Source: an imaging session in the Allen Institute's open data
# Cells that fill the gap: excitatory neurons in a running mouse's visual cortex that fire when the picture is missing

In one patch of this mouse's visual cortex, a few cells responded most to no picture at all. When a flash was dropped from a regular series, summed activity in a field of the lateromedial area (LM) rose to about three times that of an ordinary flash cycle, and more than twice that of the picture change the mouse was paid to notice. Three cells supplied most of this, while most of their neighbours grew quieter.

Those three were the strongest of a small minority, called gap cells here. They look at first like detectors of a broken prediction. Their other habits suggest something plainer: pictures hold them down, running drives them up, and the typical one nearly doubles its response over an hour. Around them, the ordinary picture cells held two more surprises. Responses rose sooner in LM than in primary visual cortex (V1), and the population clearly identified three pictures that the mouse mostly ignored.

## The circuit and the experiment

V1 receives the main visual input from the thalamus, and its neighbour LM is usually counted as the next stage. In both, inhibitory cells regulate the excitatory ones. Somatostatin (SST) cells inhibit excitatory cells, and vasoactive intestinal peptide (VIP) cells inhibit SST cells, so VIP activity can release excitatory cells from inhibition. No inhibitory cells were recorded here, and every statement about their role in this mouse is inference.

This Allen Institute session followed 288 excitatory cells in one adult female, using the calcium indicator GCaMP6f imaged about 11 times a second. There were 185 cells in V1 at 276 µm depth, 83 in upper LM at 265 µm and 20 in deep LM at 361 µm. The two shallower fields probably lie near the border of layers 2/3 and 4, so differences between them could reflect layer as well as area. "Activity" below means the size and frequency of calcium events, a rough proxy for firing that favours cells with large signals.

For an hour, one of eight natural pictures flashed for 250 ms, with 500 ms of grey between flashes. The picture repeated until it changed, and a prompt lick after a change earned water. On 172 occasions a repeat was omitted. Five minutes of grey came before and after, and a short film closed the session. The mouse had trained on other pictures, and this was her fourth session with these. She ran for 89% of the task, and her median speed was 41 cm/s.

A third of the cells (61 in V1, 35 in LM) were picture cells, with clear, selective responses to repeated flashes. Many of the rest were simply not engaged by these eight pictures: 72 of the 172 cells that were neither picture cells nor gap cells responded reliably to the film.

## The gap cells

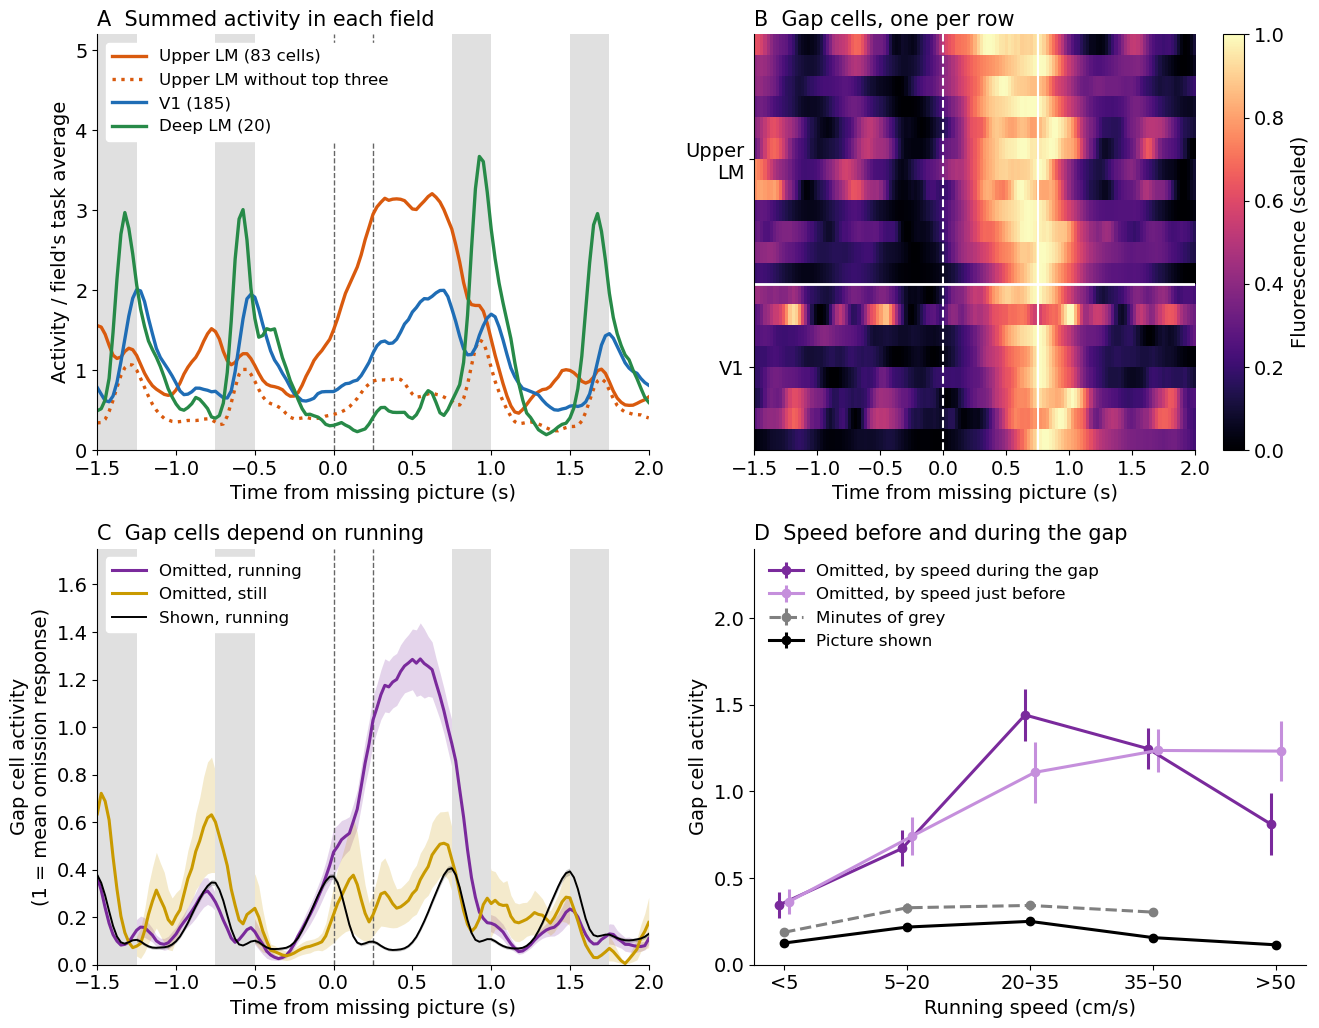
*Grey bars mark pictures, and dashed lines the missing one. The solid vertical line in B marks the picture's return. Shading and error bars are standard errors.*

### 1. Three cells make an omission the largest event in upper LM

Twenty cells rose clearly during omissions in both fluorescence and calcium events: 12 in upper LM (14%), 8 in V1 (4%) and none in deep LM. Cells picked on half of the omissions were five to seven times more active on the other half than at the same point in an ordinary cycle. Over a whole cycle, an omission multiplied total activity by 3.1 in upper LM and by 1.5 in V1. In deep LM it roughly halved activity, as expected of cells that have lost their stimulus.

The work was very unevenly shared. Three LM cells supplied 86% of that field's extra activity late in the gap, and 48% of all its activity during the task. Their fluorescence rose by 77 to 202%, against 12% for the median gap cell. Each of the three fired on nearly two thirds of omissions, and the median gap cell on one fifth. Without these three, an omission evoked slightly less than a change (0.9 times). The median upper LM cell fell to a third of its usual activity. A looser definition admits about 15% of cells in both V1 and upper LM, so these fields differ more surely in the strength of their gap cells than in their number.

The signal came from the cell bodies. It was about twelve times larger there than in the surrounding neuropil, the mesh of axons and dendrites, and it survived complete subtraction of that background. The eyes did not shift systematically during omissions.

Gap cells may be an extreme form of the cells that prefer weak contrast, which in V1 are commonest in layer 2/3 (Millman et al., 2020, eLife). But 20 deep cells are too few to establish their absence lower down, and electrical recordings in this task found cells that fire between pictures to be commoner in deeper layers (Nitzan and Buzsáki, 2025, Science Advances).

### 2. The response begins before anything is missing

LM gap cells began to climb about 300 ms after each picture ended, whether or not the next one would come. By the time it was due, they had reached about 40% of their eventual omission peak. If it appeared, their activity fell by about 80% within 200 ms. If it did not, they kept climbing for another 350 ms and stayed high until a picture returned.

V1 gap cells were slower. Their fluorescence reached half its peak 400 ms after the missing onset, against 210 ms in LM. Only three of the 20 cells depended significantly on which picture was missing.

The simplest account is recovery from suppression. Each picture recruits inhibition, the inhibition wears off, and an omission lets the recovery run on. In keeping with this, 15 of the 20 ranked in the most active fifth of their field when the mouse ran in front of a steady grey screen, with no picture to expect. Nitzan and Buzsáki likewise found visual cortical cells ramping through omissions without a break at the expected time.

Two observations do not fit a mere return to rest. The median gap cell was four times more active during an omission than during steady grey, with the mouse running in both cases. And in V1 the climb steepened after the picture was due, although in LM the steepening was not reliable. A rebound from inhibition could explain both, but so could a contribution from expectation. Nor does every visual input silence these cells: 15 responded reliably to parts of the film.

### 3. The response is strong during running, and strongest when the mouse then slows

When the mouse stood still, the gap response fell to a quarter of its running size (28 still and 129 running omissions). Eighteen of the 20 cells showed the drop. Most still moments involved licking, but the few without licks also gave little response. Pupil size, an index of arousal, explained nothing further. On the steady grey screen, running raised the activity of the median gap cell two- to threefold, while the median of the other cells fell to about 60%.

The response was about 40% smaller when the mouse ran above 50 cm/s during the gap than at 20 to 50 cm/s. Yet her speed just before the gap made no such difference, because what she did next mattered. The response was two and a half times larger when she broke off a sprint (18 omissions) than when she kept it up (27). It remained strong at a steady moderate speed, and slowing during an ordinary flash did not evoke it. The cells may help to prompt the slowing, or share a cause with it.

Gap cells therefore signal a combination: the animal is moving and the screen is blank. VIP cells are known to be excited by running and suppressed by strong contrast (Millman et al., 2020), and to ramp up between flashes and through omissions in this task (Garrett et al., 2020, eLife). A reasonable guess is that gap cells are the excitatory cells they release most effectively. That guess does not explain the weak response in a sustained sprint. Nitzan and Buzsáki also found ramping cells especially sensitive to running, although their time course was preserved at high and low speeds.

### 4. Over the hour, most gap cells strengthen while V1 picture cells fade

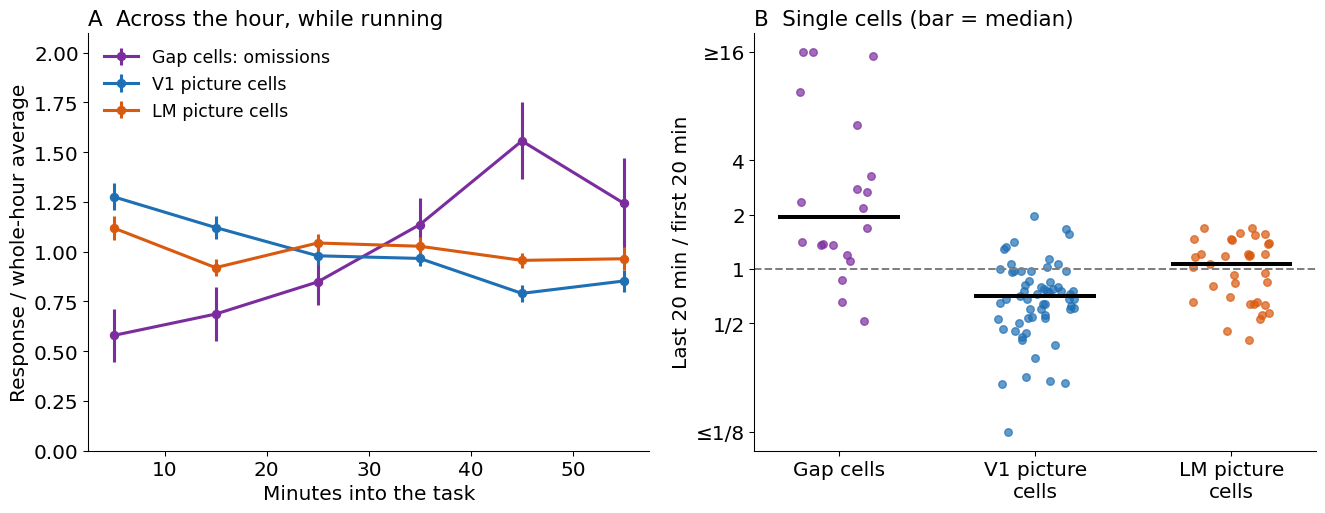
*Gap cells are measured by calcium events, and picture cells by the fluorescence response to their preferred picture.*

Between the first and last 20 minutes, the omission response of the median gap cell grew 1.9-fold, and 17 of the 20 cells increased. Their fluorescence gave a similar figure, 1.7-fold. The three dominant LM cells changed less (1.4, 1.3 and 0.6 times), and the gap cells' share of upper LM activity stayed near 60%. Meanwhile the median V1 picture cell fell to 71% of its early response, and 51 of 61 declined. LM picture cells showed no reliable change, although the neuropil response to flashes shrank by a fifth to a quarter in all three fields.

These comparisons use only running periods, in which speed (40 against 42 cm/s) and pupil size were nearly the same early and late. A drift in focus is unlikely to explain the growth, since the 13 gap cells whose resting brightness stayed within 2% still grew 1.7-fold.

The growth was not specific to omissions. The small ramp before ordinary flashes also doubled. Gap cells seem to have become generally easier to excite between pictures, which need not mean that they learned anything about missing ones.

Other work shows that V1 responses decline over minutes of repetition (Chaloner and Cooke, 2022, Frontiers in Cellular Neuroscience). It also shows that omission activity, in both VIP and excitatory cells, is greater with familiar pictures than with new ones (Garrett et al., 2020). This mouse may still have been growing familiar with the set. If fading picture responses recruit less inhibition, gap cells would gain as picture cells lose. One session cannot separate that idea from a slow change of state, although she was not giving up: she received 37 rewards in the last 20 minutes and 29 in the first.

## The picture cells

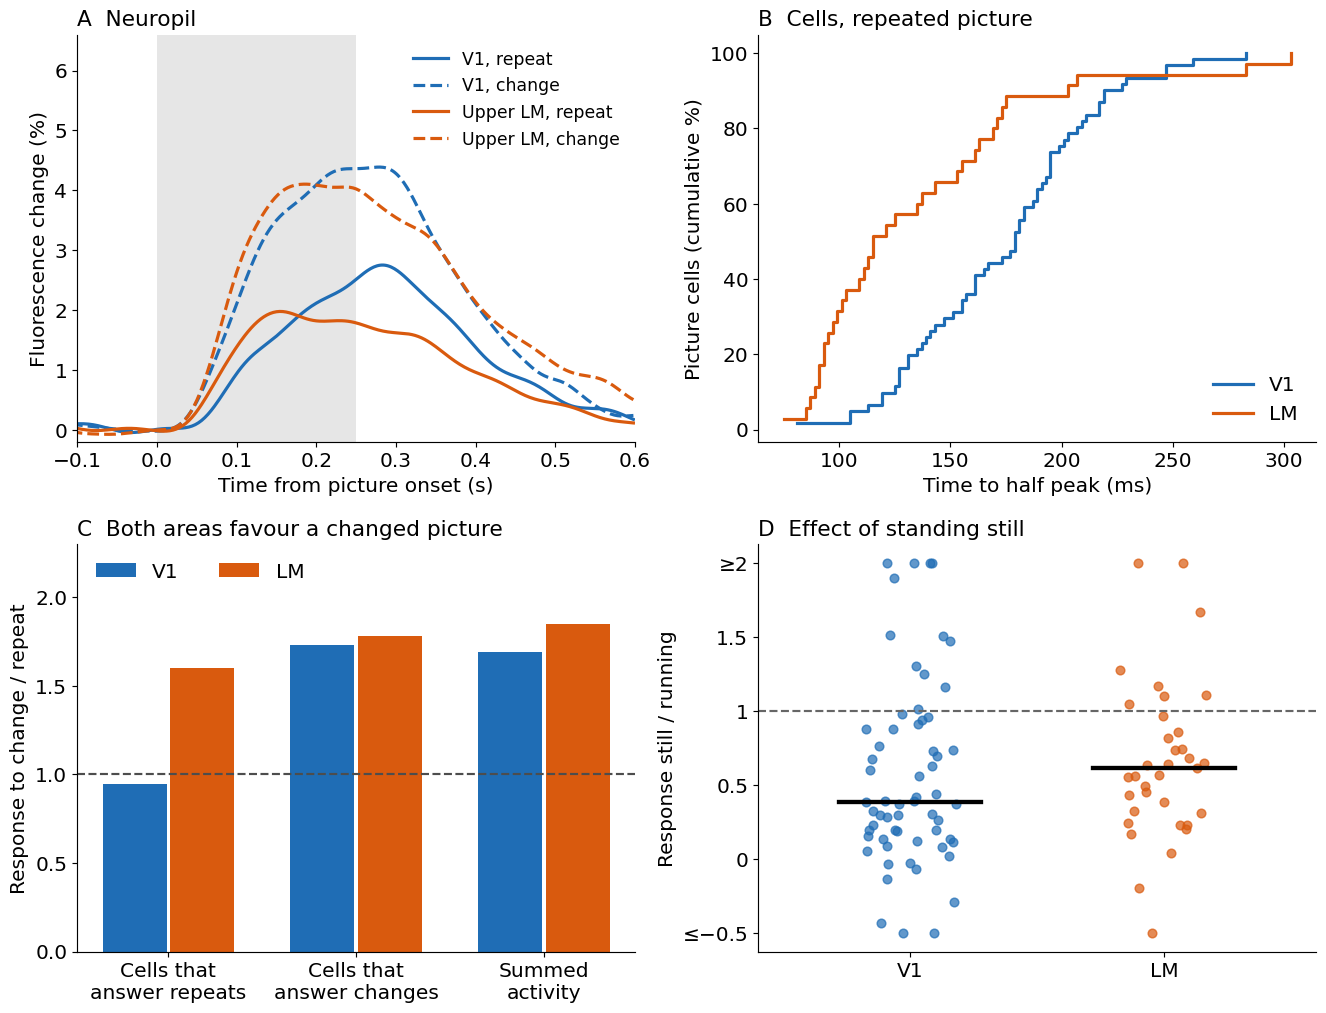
*In A the grey bar marks the picture. Cell values in C are medians. In D each dot is a cell and the bar is the median.*

### 5. Responses to a repeated picture rise sooner in LM than in V1

The anatomical hierarchy predicts that V1 should lead. Here, the median LM picture cell reached half its peak about 115 ms after a repeated picture appeared, and the median V1 cell took about 180 ms. The difference held among cells with responses of similar size, and after complete removal of the neuropil signal.

The neuropil itself showed the same order for all eight pictures, and revealed that the lag depends on repetition. At half peak, V1 trailed upper LM by 49 ms on repeats but by only 17 ms on a changed picture. Among the cells, the lag narrowed to about 20 ms. A timing error between fields could shift these values, but could not make them depend on the stimulus.

Much of the lag arose because V1 kept rising for longer. Its neuropil started only about 20 ms after LM's on repeats, and at the same time on changes. On repeats, LM peaked at about 155 ms and V1 at about 285 ms. Repetition may weaken the fast, thalamus-driven part of the response in this V1 patch and leave a slower part sustained by local or feedback connections. LM could be getting its early drive from other V1 cells, or from the thalamus. The fields may also view different parts of the screen, so this result does not show that LM drives V1.

The sequence continued after the picture vanished. Fifteen cells, seven in V1 and eight in LM, peaked 130 to 270 ms after its end, and several strongly favoured a single picture. They probably respond to its disappearance, or else very late to its onset.

### 6. Both areas favour a changed picture, but LM recovers faster from repetition

A change raised summed activity, gap cells aside, 1.7-fold in V1 and 1.9-fold in LM. The median LM picture cell responded 1.6 times as strongly when its preferred picture was new as after several repeats. V1 was more mixed. Its picture cells, which by definition answer repeats well, typically gained nothing. But cells picked for answering changes gained about 1.75-fold in both areas, on separate trials.

In LM the advantage was gone by the second flash, even when the mouse kept running, and further repeats removed almost nothing more. A single omission restored most of it, to 1.5 times. V1 gained little from the pause, at most about 1.2 times however its cells were picked. Whatever adapts in LM therefore acts in one step and recovers substantially during 1.25 s of grey, as short-term synaptic depression might.

Running strengthened picture cells in both areas, and somewhat more in V1. When the mouse stood still, the median response fell to about 40% of the running value in V1 and about 60% in LM. The two groups overlapped widely, but the contrast remained in slow periods free of licking. It was smaller in the neuropil (70% against 77%). A guess is that slow V1 responses rely on amplification within cortex, which running releases from inhibition.

## What the mouse did with the signal

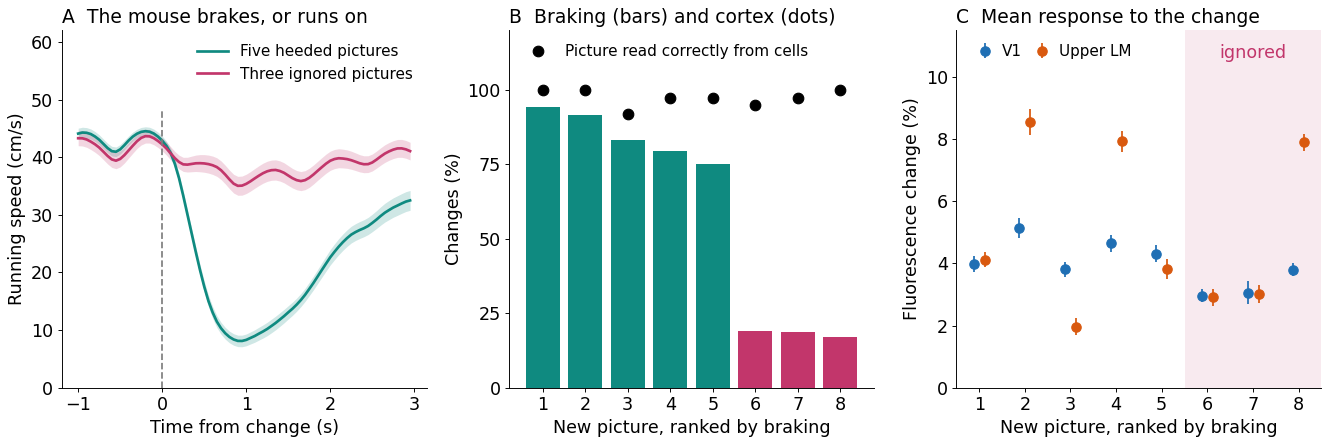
*Braking means at least halving the running speed within about a second of the change. Panel C averages all cells other than gap cells.*

### 7. The cortex identifies three pictures that the mouse mostly ignores

By the task's own score she did badly, with rewarded licks on 74 of 304 changes. That understates what she saw. On 52 more she licked just too late, and she often braked without licking at all. She braked for 60% of the changes that came while she was running, but for only 5% of sham changes.

Braking divided the pictures sharply. Changes to five of them made her brake 85% of the time, and changes to the other three only 18%. The same split appeared in independent halves of the trials. Direction mattered greatly: going from an ignored picture to a heeded one triggered braking on 72 of 78 occasions, and the reverse on 6 of 71. She cannot have been responding only to how different two pictures were.

The recorded cells had no such blind spot. On trials set aside for testing, their activity in the first 350 ms identified the new picture 97% of the time, for heeded and ignored pictures alike, where chance is 12.5%. They also distinguished a change from a repeat nearly as well for ignored pictures as for heeded ones, scoring 0.87 against 0.91 on a scale where 0.5 is chance and 1 is perfect.

Response size offers a partial explanation. Ignored pictures raised V1 fluorescence by 3.3% on average, against 4.4% for heeded ones. Yet in upper LM the most ignored picture evoked one of the largest responses (7.9%), and a well-heeded picture the smallest (2.0%). For a given picture, larger responses predicted braking only weakly, with correlations of 0.09 to 0.14.

Such asymmetries are known in this task, and a model that detects changes through depressing synapses partly reproduces them (Hu et al., 2021, PLoS Computational Biology). This mouse may have been using a crude signal, such as a surge in total activity across much more cortex than was imaged, while leaving precise information about identity unused.

She did react to omissions. She licked during only 3% of them, but when running she slowed by 16 cm/s within a second and a half, against 4 after an ordinary repeat. She also licked at 14% of the returning pictures, against 3% of ordinary repeats. The same model makes this error. Its synapses can recover during the pause, much as the LM picture cells did.

## What this session adds

In this one mouse, picture cells alternated on every flash with a much smaller group, led by three LM cells, that fired when the screen went blank during running. The ramp between flashes is known from other work. The particular facts here are its concentration in so few cells, its link to running and slowing, and its growth within a session. Varying the interval between pictures would test whether any of it reflects expectation. In passively viewing mice, that test favoured recovery from the last stimulus over prediction of the next (Huang et al., 2026, Science Advances).

